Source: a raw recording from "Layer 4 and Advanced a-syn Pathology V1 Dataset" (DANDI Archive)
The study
Alpha-synuclein preformed fibrils, which seed Lewy-like aggregates, were injected into mouse primary visual cortex (V1), and neuronal calcium was imaged there in vivo: layer 4 at 3-6 months after injection, and another mouse line at about 11-13 months.

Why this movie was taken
It is one of many runs collected to follow V1 activity, not chosen for what it shows. It shows live Scnn1a-Cre:GCaMP8s mouse 1101 at 3 months; the file does not say whether it received fibrils or was a control. GCaMP8s, mainly in layer 4 excitatory neurons, brightens when they fire; it does not label aggregates. The run is labelled DG, read as drifting gratings; stimulus times are not stored. Left: two-photon fluorescence, fixed contrast. Right: dF/F of the same field against each pixel's 30th percentile, 0% (black) to +151% (white); fine speckle is noise, embossed edges are motion. The excerpt is raw frames 54-653 of 1500, recorded at 10 Hz and averaged in fours: 150 frames, 0-59.6 s of clip time, about 0.4 s each, so brief events are blurred. Frames were rigidly aligned and smoothed. Scale and depth are not given; the view may be rotated or mirrored.

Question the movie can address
Which labelled cells, if any, change in brightness during the run, when, and how are any changes distributed over the field?

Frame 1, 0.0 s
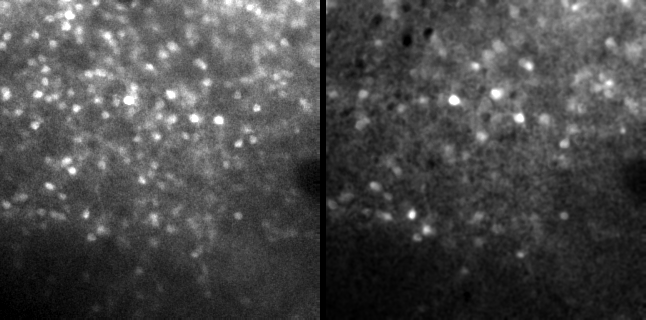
The labelled cells are mostly excitatory layer 4 neurons of mouse visual cortex, the main cortical recipients of thalamic visual input, which they relay to neighbours and to layer 2/3. Spiking opens voltage-gated calcium channels, and GCaMP8s brightens as it binds the incoming calcium, so each soma reports its recent firing. In other mice about 90% of layer 4 neurons respond to gratings, each with its own preferred directions [PMC7092962], so a single grating should favour a tuned subset, while running and arousal can raise activity more broadly. The run can show which cells fire together and when, but not fibril pathology, since aggregates are unlabelled and this animal's treatment is unknown.

At the start the population is already broadly active: about one in five visible somata stands clearly above its surroundings in dF/F, including three strong ones near the middle of the densely labelled region and a small group at its edge. Many cells that are bright in raw fluorescence barely register in dF/F, so resting brightness probably reflects expression or basal calcium rather than current firing. Neuropil across the populated region is about 50% above its baseline, probably from pooled dendritic and axonal calcium, although bleaching or a focus shift could contribute. Two somata that look dark lie near their own baseline, so they are probably silent cells outlined by raised neuropil. The dark patch at the edge of the field is probably a blood vessel's shadow.

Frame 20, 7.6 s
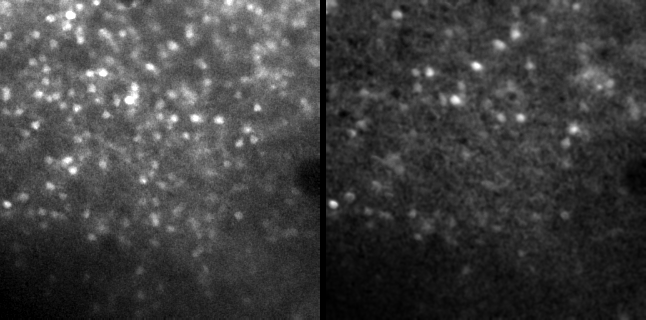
The layer 4 population holds a broad, sustained active state, and individual neurons trade prominence within it. About a fifth of the visible somata stay clearly above their surroundings until about 6.4 s, and neuropil stays near 50% above baseline. Of the three strong central cells, one loses about a quarter of its signal by 1.6 s and keeps declining, while the other two stay bright until about 7 s and are weaker by 7.6 s. The pair at the edge of the labelled region also declines gradually after 1.2 s, as another edge neuron rises to a peak near 5.2 s. A local cluster and its surrounding neuropil strengthen over the same period, as do two neurons toward the vessel shadow, then the cluster dims. Signals lasting seconds probably reflect repeated firing, since GCaMP8s decays faster than that after brief spiking. Running or high arousal could sustain such a state, and successive gratings could reshuffle the leading cells, but without behaviour or stimulus times neither can be tested.

Between 6.0 and 7.6 s the neuropil drops from about 53% to 39% above baseline. The abruptness argues against bleaching; a network lull or slight focus shift could explain it.

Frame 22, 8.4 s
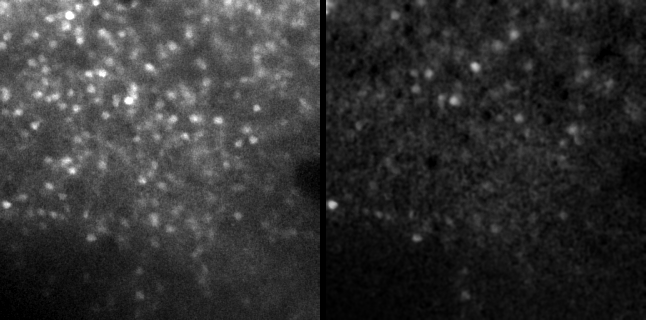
The layer 4 network drops out of its sustained active state, as neurons and neuropil quieten together. Neuropil falls from 39% to 26% above baseline in one 0.4 s step and to about 22% by 8.4 s, and the share of clearly active somata more than halves. The cluster with the glowing neuropil fades stepwise until only weak somata remain by 8.4 s. The pair near the middle of the field and the neurons toward the vessel shadow also dim over the same 0.8 s. This graded decline fits calcium being cleared after firing slows, perhaps as shared visual drive or arousal falls, though no stimulus or behaviour record can test that. The lull is incomplete: one edge neuron and two central cells remain well above baseline, so they are probably still firing or clearing larger calcium loads.

Two neurons at and beyond the sparse border brighten at 8.4 s against the trend. The somata also shift slightly together, so brain movement through the focal plane could explain these gains and part of the decline. A soma that now looks dark has only fallen to its own baseline, as expected of a silent cell among brighter neuropil.

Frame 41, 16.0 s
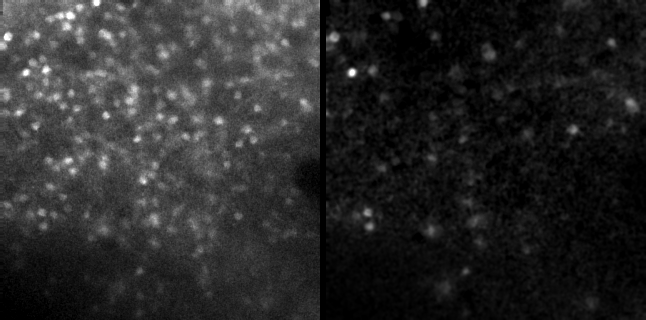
Layer 4 activity resumes in a different set of neurons rather than in those that had just fallen quiet. The earlier active cells are mostly faint by 9.6 s. By 10.8 s two close neighbours, with a weaker third, switch on strongly; one is still bright at 16.0 s while its partner has faded, so their firing is probably sustained but not locked together. A central neuron peaks at 12.0 s and has dimmed by 13.6 s, when another soma flashes, a patch of somata and neuropil strengthens toward the sparse border, and several neurons on the vessel side light up.

By 16.0 s most of these have weakened and the neuropil is darker than at 8.4 s, so the earlier lull was only a partial dip. A pair near the sparse border brightens as the rest quietens. Changing visual input or spontaneous ensembles could explain this turnover, but adjacent bright-dark edges and blurred patches suggest that movement or a focus change contributes, especially to the weaker changes.

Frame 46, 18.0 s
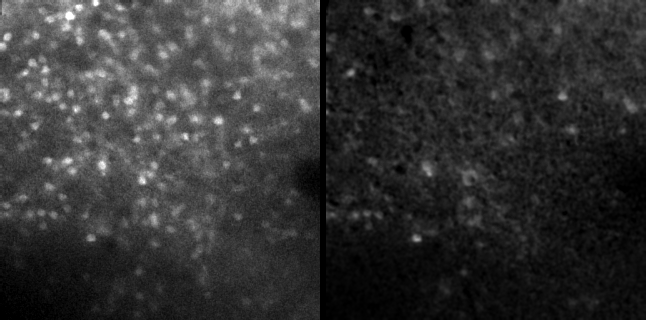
The layer 4 network falls to its quietest point so far, then becomes active again across much of the field with different leading cells. By 16.8 s most active somata have faded and the neuropil is near or below baseline. The strongly active neuron left over from the earlier neighbouring group outlasts this lull but dims over about 2 s, probably as its firing slows and calcium is cleared.

Neuropil signal starts returning weakly at 17.2 s and reaches about 24% above baseline by 18.0 s. Several somata strengthen from 17.6 s: two in the densely labelled region, one at the sparse border and one on the vessel side. One of the central pair appears as a ring, as expected when GCaMP is excluded from the nucleus. Renewed visual drive or arousal could raise both neuropil and selected cells. The embossed edges at 17.6 s show tissue movement, so a focus change may contribute. The persistent dark spots say less about movement: most are labelled somata that brighten less than the neuropil around them, so they are probably cells that did not join in.

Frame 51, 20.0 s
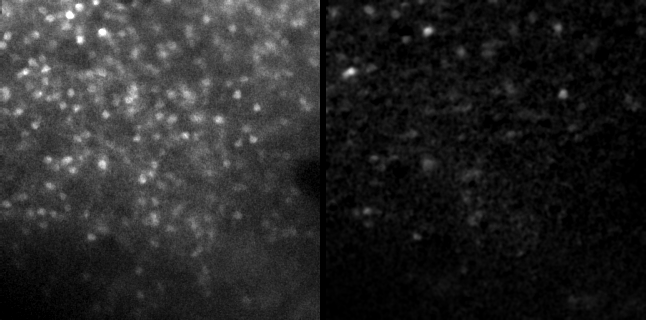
The broad activation proves brief: neuropil signal peaks around 18.4-18.8 s, then falls in steps to near baseline by 20.0 s, while a few layer 4 neurons keep firing or start anew. The central ring-shaped neuron and its neighbours fade with the neuropil, and the sparse-border soma holds until 19.6 s before dimming. The vessel-side neuron strengthens to 18.8 s and stays well above baseline. One neuron in the densely labelled region switches on abruptly at 19.2 s. At the edge of the field, the long-active neuron left over from the earlier neighbouring group rekindles, from about 65% above baseline at 18.8 s to about 100% at 20.0 s, though it had been brighter before the lull.

These late somata rise as the neuropil falls, so local firing, not a shared background change, best explains them. Sparse tuned responses or spontaneous firing would both fit. A soma close to the newly active neuron, near its own baseline at 18.0 s, is about 35% above it by 19.6-20.0 s. Because the surrounding signal is falling, it probably joined its neighbour's firing.

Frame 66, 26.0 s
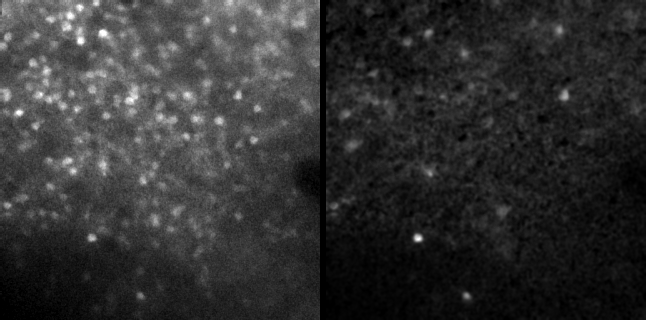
The layer 4 network falls into another deep lull, partly reactivates, dips again, and restarts, with some of the same neurons taking part each time. The rekindled edge neuron fades by 20.8 s and is almost gone by 22.0 s. The neuron that switched on at 19.2 s dips to about 40% above baseline at 20.8-21.2 s, then holds at roughly 60-80%, so it probably keeps firing. Neuropil signal vanishes at 20.8 s, returns to about 20% by 22.4 s, falls at 24.0-24.4 s and rises broadly again at 25.6-26.0 s. Its sharp falls near 16.2, 20.2 and 24.2 s are about 4 s apart, which hints at a repeating drive.

The sparse-border neuron active near 18-19 s fires in two more bouts: it is bright at 22.0-23.2 s, weak at 24.8 s and strong again at 26.0 s, when another neuron beyond the border also brightens. The vessel-side neuron, nearly silent since 20.8 s, returns too. A repeated stimulus would re-engage the same cells in this way, though shared arousal could as well. Movement hardly explains such strong, isolated somata, and the new dark spots at 26.0 s are mostly somata that brighten less than the neuropil around them.

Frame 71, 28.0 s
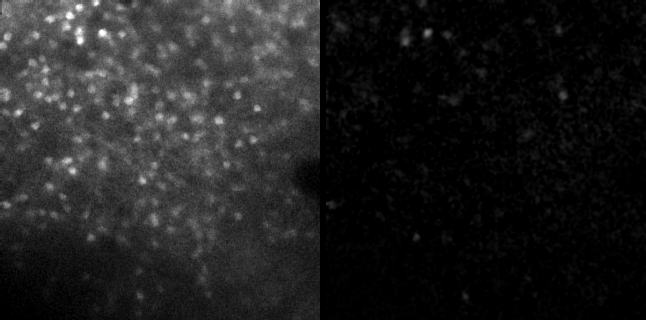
The layer 4 network sinks into another lull, but single neurons and neuropil quieten at different rates. The strong sparse-border neuron dims stepwise from 26.0 s to a faint remnant at 28.0 s, and the neuron beyond the border fades alongside it. A graded decline over about 2 s is longer than GCaMP8s needs to decay after a few spikes, so their firing probably tapers off. The vessel-side neuron also weakens but stays detectable.

A few central somata, raised at 26.4-27.2 s, fade soon after. The two neighbours first active together near 20 s run counter to this: one stays bright throughout and the other strengthens to about 27.6 s, so they are probably still firing.

Neuropil signal declines gently until 27.6 s, then drops to near baseline within 0.4 s. This is the fourth sharp fall in a row about 4 s apart, after those near 16.2, 20.2 and 24.2 s. Such regular timing fits the end of a repeated stimulus better than chance focus shifts or spontaneous lulls. Movement locked to the stimulus is not excluded, but the somata scarcely move during this fall.

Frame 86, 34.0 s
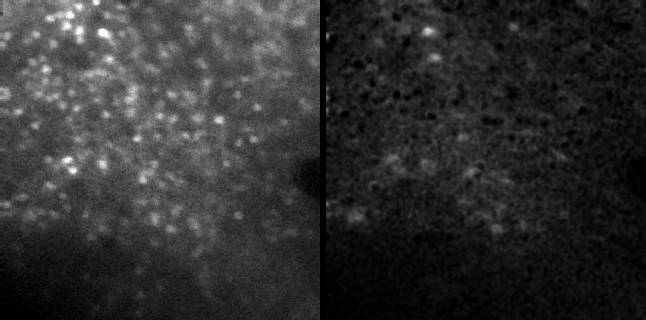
The layer 4 network passes through its deepest lull so far, then restarts with a few strongly active neurons, some of them repeat participants. The two edge neighbours fade by 28.8 s, and by 30.0 s almost no soma or neuropil stands above baseline. The steadier neighbour returns at 31.2 s with weak neuropil signal, beside a neuron adjacent to its former partner. By 32.0 s it, a second edge neuron, a soma in the densely labelled region and the familiar vessel-side neuron are bright.

These four stay bright at 32.8 s although the neuropil has dropped back to baseline, so local firing explains them better than a shared background change. The neuropil fall at 32.4 s again comes about 4 s after the last. The return of known cells on this cycle fits recurring visual drive.

By 34.0 s the vessel-side neuron has faded, the first edge neuron persists, and neuropil and patches near the sparse border brighten broadly. The many dark spots are mostly labelled somata that gain about 9% from the lull while the neuropil around them gains about 33%, so most are probably silent cells. Smeared somata show some movement too, which may contribute to a new soma beside the edge neuron.

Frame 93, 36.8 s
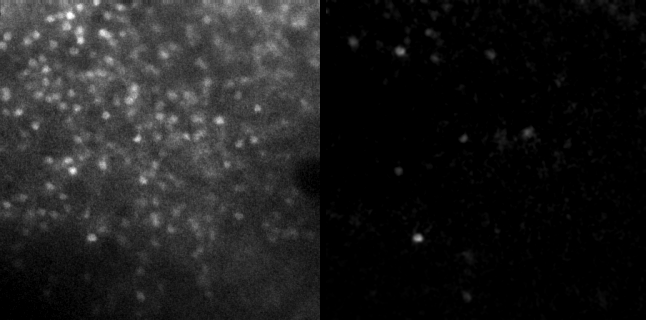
The layer 4 network hands over from the cells active at 34.0 s to a sparse mix of new and returning neurons, which keep signalling as the diffuse signal collapses. The first edge neuron dims gradually, while one of a close pair of neurons brightens at 34.4-34.8 s and then declines. Two neurons in the densely labelled region rise from 35.2 s, and a central soma and a nearby patch are clear by 36.0 s. The sparse-border neuron seen in the bouts near 18, 22 and 26 s switches on again at 36.4 s, becoming the strongest cell by 36.8 s as another edge soma also brightens. These staggered onsets suggest separate bouts of firing within one active phase rather than one synchronous volley, as expected if cells respond to different parts of a stimulus or fire spontaneously.

Neuropil then falls from weakly raised to at or below baseline within 0.4 s at 36.8 s, keeping to the roughly 4 s spacing of earlier falls. Sparsely labelled tissue loses a similar fraction of its signal but far less fluorescence in absolute terms. That fits a loss of shared neuropil signal, including out-of-focus light, and argues against leaking stimulus light.

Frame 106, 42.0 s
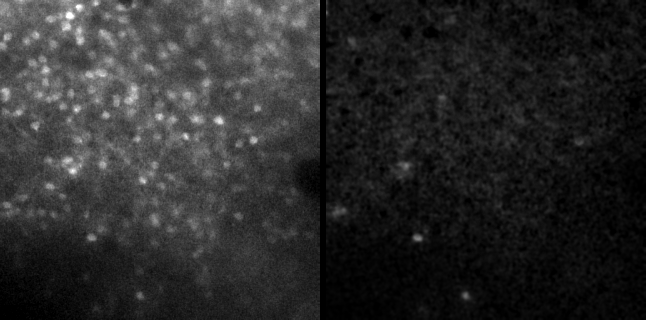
The layer 4 network winds down to near silence, then restarts with a repeat participant in the lead. The sparse-border neuron that returned at 36.4 s stays strong until about 38.8 s, then fades by 39.6 s. Most neurons in the densely labelled region weaken over the same period. By 40.4 s almost nothing exceeds baseline, a lull at least as deep as the one near 30 s.

The sparse-border neuron returns weakly at 41.2 s and is bright by 42.0 s, alongside a neuron beyond the border, a compact group of somata and a pair near the edge. Its fifth bout since 18 s, again during an active phase of the field, fits recurring visual drive better than spontaneous firing.

Neuropil signal rises sharply at 38.4 s, fades, falls below baseline at 40.0 s and rises again by 42.0 s, so the roughly 4 s cycle continues. The somata scarcely move during these two rises, and the dark spots are cells at their own baseline, so lateral movement contributes little. A small change of depth remains possible, and could add to the group's blurred halo.

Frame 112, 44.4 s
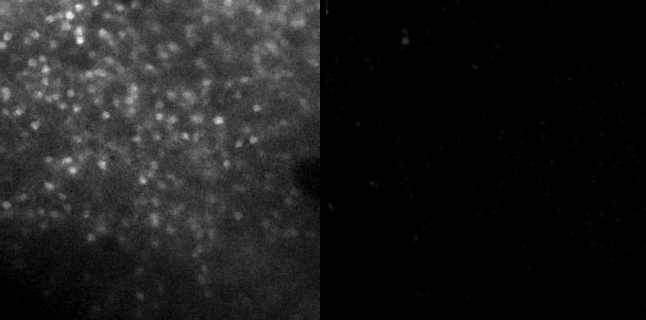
The layer 4 network hands activity to neurons that have led before, then drops into one of its deepest lulls. The sparse-border neuron holds its signal until about 43.2 s, then fades over roughly a second as its firing probably stops and calcium is cleared; the neuron beyond the border declines earlier. The compact group loses its bright soma after 42.4 s, leaving a blurred glow that fades.

As these cells quieten, the neuron that was the weaker of the two neighbours near 20-28 s switches on at 42.4 s and is joined by an adjacent one around 43.2-43.6 s, the same soma that lit beside this group at 31.2 s. A soma beside the fading group flashes at 43.6 s, and another peaks at 44.0 s. Such staggered onsets again favour separate bouts of firing.

Neuropil signal falls in rapid steps at 44.0 and 44.4 s, until almost the whole field lies at or below baseline, once more about 4 s after the previous fall. The somata barely move as this happens, so loss of shared input is the likelier cause, with a depth change still possible. The late neuron remains visible, suggesting its activity has not fully ended.

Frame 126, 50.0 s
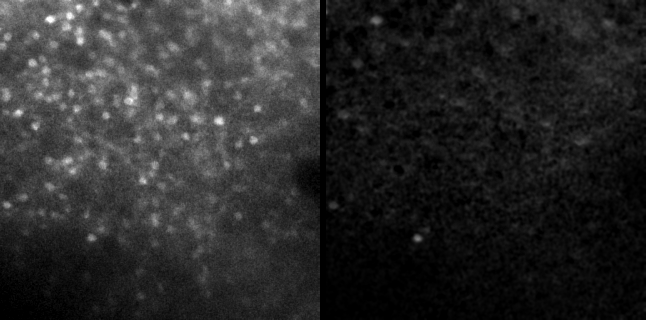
The layer 4 network passes through near-complete silence, partly reactivates, falls quiet again, then begins another diffuse rise. At 45.2 s almost only the late neuron of the densely labelled region exceeds baseline. It is stronger at 46.4 s and fades by 48.0 s, confirming that its activity had not ended.

The recurring sparse-border neuron is bright at 46.0-47.2 s, faint at 48.0-49.2 s and bright again at 50.0 s. An edge neuron and the vessel-side area join around 47.2 s. A densely labelled neuron is clear by 48.0 s although the neuropil has collapsed, so local firing explains it best.

Sharp neuropil falls have now come every 4 s or so since 16 s, the latest at 48.0-48.4 s, with rises about 1.5-2 s after each. This fits a grating shown for part of each cycle. In other mice, layer 2/3 neuropil responds to repeated gratings more reliably than neighbouring somata do [PMC5519560], which would explain a regular diffuse signal over variable cells. Leaking stimulus light is unlikely, because the brightest tissue gains more than ten times as much fluorescence as the darkest. The dark spots at 50.0 s are cells near their own baseline, so they do not require movement.

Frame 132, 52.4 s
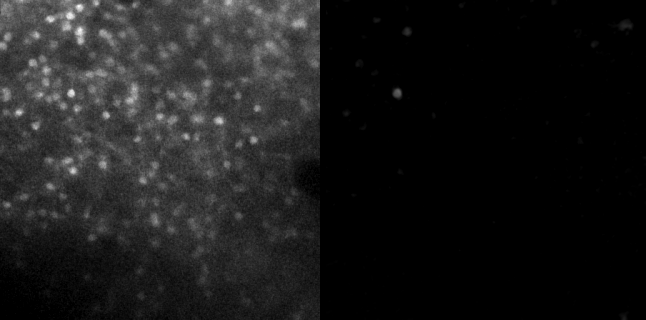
The layer 4 network completes another active phase and falls back to near silence, with one brief, sharply timed response standing out. A vessel-side neuron jumps from a faint smear to the field's brightest soma within 0.4 s, at 50.4 s. It is clearly dimmer by 50.8 s and faint by 51.6 s. This fast rise and graded decay fit a short burst followed by calcium clearance, unlike the sustained bouts seen earlier. A neighbour, raised since 50.0 s, looks strongest at 50.8 s, but embossed edges across the field then mean movement may account for that.

The sparse-border neuron fades by 51.2 s. As these cells decline, a densely labelled neuron emerges at 51.6 s, peaks near 52.0 s and persists at 52.4 s against a collapsing neuropil signal, so local firing explains it well.

Neuropil falls in steps from 51.2 s to baseline or below by 52.4 s, extending the 4 s cycle. Fading visual drive is the likeliest cause; movement at 50.8 s is real but too brief to produce a cycle this regular.

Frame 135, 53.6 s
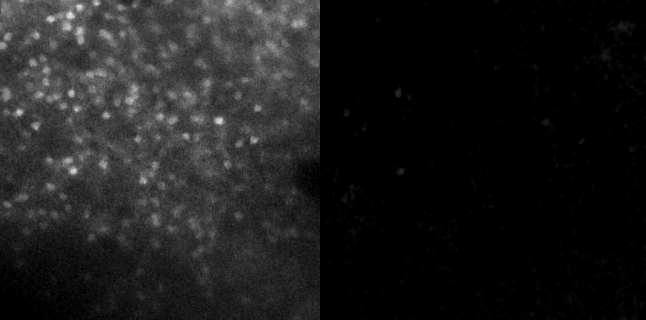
The layer 4 network stays in its lull as the last strongly active cell winds down. The densely labelled neuron that peaked near 52.0 s dims stepwise, clearly weaker by 52.8 s and faint by 53.2 s, while another soma in that region fades alongside it. With neuropil flat at or below baseline, this decay probably reflects firing that has slowed or stopped and calcium being pumped out of the cytoplasm, rather than a falling background.

Only weak signals replace them: a soma toward the vessel side rises slightly at 53.2 s and persists at 53.6 s, when another densely labelled soma also becomes faintly visible. Both are too dim to separate low-rate firing from small shifts in focus. Faint, patchy neuropil signal also reappears at 53.6 s, about when the 4 s cycle predicts the next rise, but it is still close to noise.

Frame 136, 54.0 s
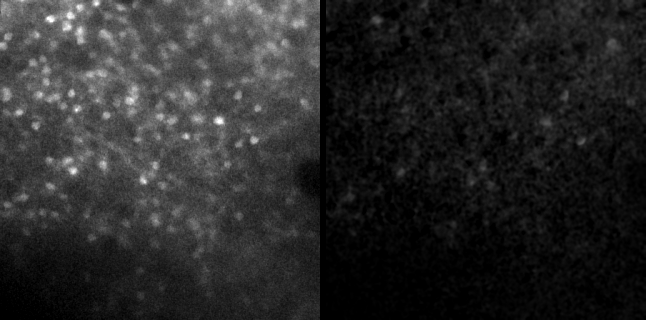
The layer 4 network leaves its lull with a diffuse rise rather than strong firing of individual cells. Within 0.4 s, neuropil across the populated region moves from about 6% below baseline to about 14% above it, on time for the 4 s cycle. The fluorescence gained scales with how brightly each area is labelled, and the darkest tissue gains very little, whereas leaking stimulus light should add about the same amount everywhere.

Pooled calcium in dendrites and axons responding to renewed visual drive fits this best. A small alignment shift at the field margin means some movement accompanies it, but the scattered dark spots are cells resting at their own baseline. Two somata brighten only as crescents along one side, which displaced cells or uneven cytoplasmic filling could each produce. The vessel-side soma first seen at 53.2 s strengthens slightly and a few others appear faintly, possibly early recruitment, but none is yet convincingly firing.

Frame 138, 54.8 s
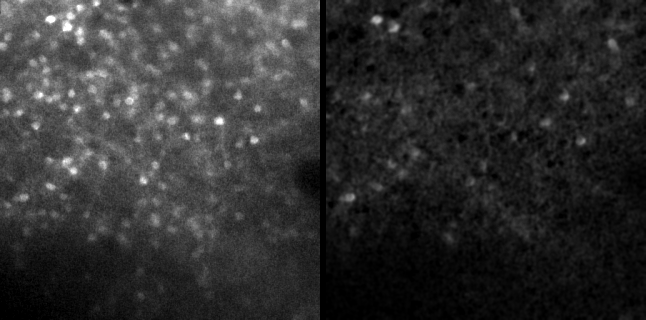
The layer 4 network moves from a weak diffuse rise into selective recruitment, with staggered onsets in scattered neurons. One neuron of a close pair at the edge of the field, which also fired near 48 and 50 s, switches on by 54.4 s, and its partner follows by 54.8 s while the first stays bright. An edge neuron nearer the sparse border strengthens over the same two steps. These compact gains also show in raw fluorescence and far exceed the neuropil change, so spike-driven calcium entry explains them best.

Several vessel-side somata brighten more modestly, among them the familiar vessel-side neuron and the one that burst at 50.4 s. The two crescents of 54.0 s have filled in, so calcium entry probably contributed to them too.

Neuropil signal keeps climbing to about 22% above baseline, including a patch near the sparse border. Diffuse signal leading strong somatic responses fits renewed shared input recruiting tuned cells, probably to a grating. The dark spots are mostly somata that brighten less than the neuropil around them, so only part of the population is recruited; movement may still colour the weakest changes.

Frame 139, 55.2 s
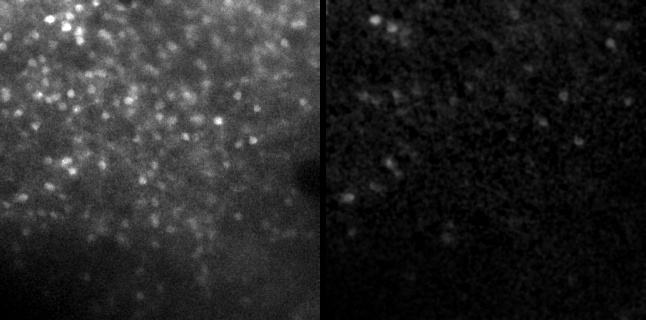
The layer 4 network begins to lose its diffuse signal while the recently recruited neurons keep theirs. Within 0.4 s, neuropil falls by about half, from 22% to 10% above baseline, across the populated region, and the patch near the sparse border fades. The close pair at the edge of the field stays bright and the edge neuron dims only slightly, so a shared background rise does not explain their signals. Continued firing or calcium not yet cleared would both fit.

The vessel-side somata weaken but remain visible, one as a clear ring of cytoplasmic signal, which supports real calcium entry. Against the falling background, a soma in the densely labelled region strengthens, probably through new firing, and another nearby appears faintly.

The fall comes 4 s after the similar step at 51.2 s, following a rise of much the same length, so it fits the same cycle of shared drive. The somata shift slightly together, so movement may sharpen the step a little.

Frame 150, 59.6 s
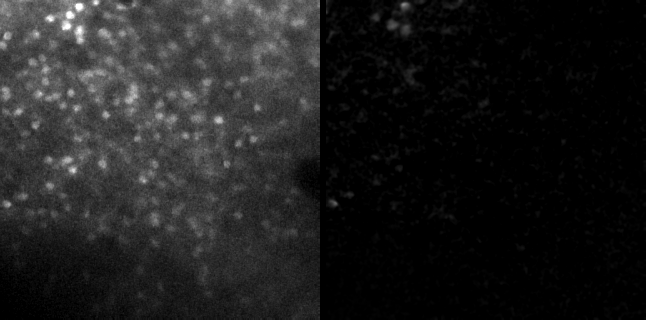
The layer 4 network sinks into a near-complete lull, then begins a weak, local restart. Neuropil is already at or below baseline by 56.0 s, again 4 s after the previous fall, while the vessel-side somata fade and several densely labelled neurons and the edge neuron remain visible. These dim stepwise and are almost gone by 57.6 s, as expected if firing stops and calcium is cleared. The first neuron of the close pair outlasts them, still clear at 57.6 s before tapering, so it probably fired longest.

No broad diffuse rise appears at 58.0 s, where the cycle predicted one, and neuropil stays at or below baseline for about 3 s. Only faint, patchy signal follows at 58.8-59.6 s. After ten rises in a row, this looks like one weak or skipped response, as a blank or poorly driving stimulus would give, rather than evidence against the cycle.

By 59.6 s the pair's second neuron and two close neighbours are modestly raised, and another soma appears at the field edge. Renewed local firing is likely, though the clip ends before it can develop, and without stimulus times no single bout can be assigned to a grating.

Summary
Layer 4 excitatory neurons receive thalamic visual input, and GCaMP8s brightens as spiking admits calcium. The minute has two regimes. Until about 7 s the population holds a broad active state: neuropil sits near 50% above baseline and about a fifth of visible somata stand out. It drops out of this at about 8 s, and other neurons lead from 10.8 s. From about 16 s the field cycles every 4.0 s: neuropil rises near 17.6, 22, 26, 31, 33.5, 38.4, 42, 46, 50 and 54 s and falls sharply about 4 s apart, with a weak or missing rise at 58 s. Within each active phase only a few percent of somata stand out. They start at staggered times, last about 1 s to several seconds, and often outlast the neuropil. Several recur, most clearly one sparse-border neuron (near 18, 22, 26, 37, 42, 46 and 50 s).

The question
The movie answers much of this. Which cells change, and when, is clear for the strong responses: compact, isolated somata brighten while neuropil is low or falling, as at 20.0, 36.8 and 48.0 s, and one vessel-side neuron jumps within 0.4 s at 50.4 s. After 16 s active cells are a scattered minority, mostly in the densely labelled region, with some at the sparse border, toward the vessel and in close pairs. Their onsets cluster in the same part of the 4 s cycle as the neuropil rise. Movement is real in some frames (17.6, 31.6, 34.0, 50.8 s) but small, and only slightly larger in active phases. Most dark spots are labelled cells near their own baseline among brighter neuropil, not displaced tissue. Single bouts cannot be assigned to a stimulus without stimulus times, and nothing here bears on fibril pathology.

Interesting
The 4.0 s cycle is probably grating-driven. Two other grating runs from the dataset, one from this mouse, show the same period clearly and a third weakly, while two spontaneous runs do not. In other mice, layer 2/3 neuropil responds to gratings more reliably than neighbouring somata [PMC5519560]. Leaking light is unlikely, because the gain scales with labelling brightness. I am confident of the period and fairly confident of its cause; stimulus-locked changes of depth remain possible. Stimulus times and a calcium-insensitive red marker would settle it.

The recurring cells may be tuned to gratings that repeat, or respond to many directions: in other mice about 90% of layer 4 neurons respond to gratings [PMC7092962]. Recurrence is clear here, but local clustering is not: pairwise correlations did not rise at short distance, although subtracting neuropil blunts that test. Tuning curves over all 1500 frames, with shuffled controls, would test both.

The early active state ends in abrupt steps, near 8 and 16 s, after which the lulls reach a nearly steady floor from about 28 s. That argues against bleaching alone. Running or arousal could hold the early state and mask the cycle, or the gratings may have started later; a focus change is less likely but not excluded. Running and pupil records would separate these.

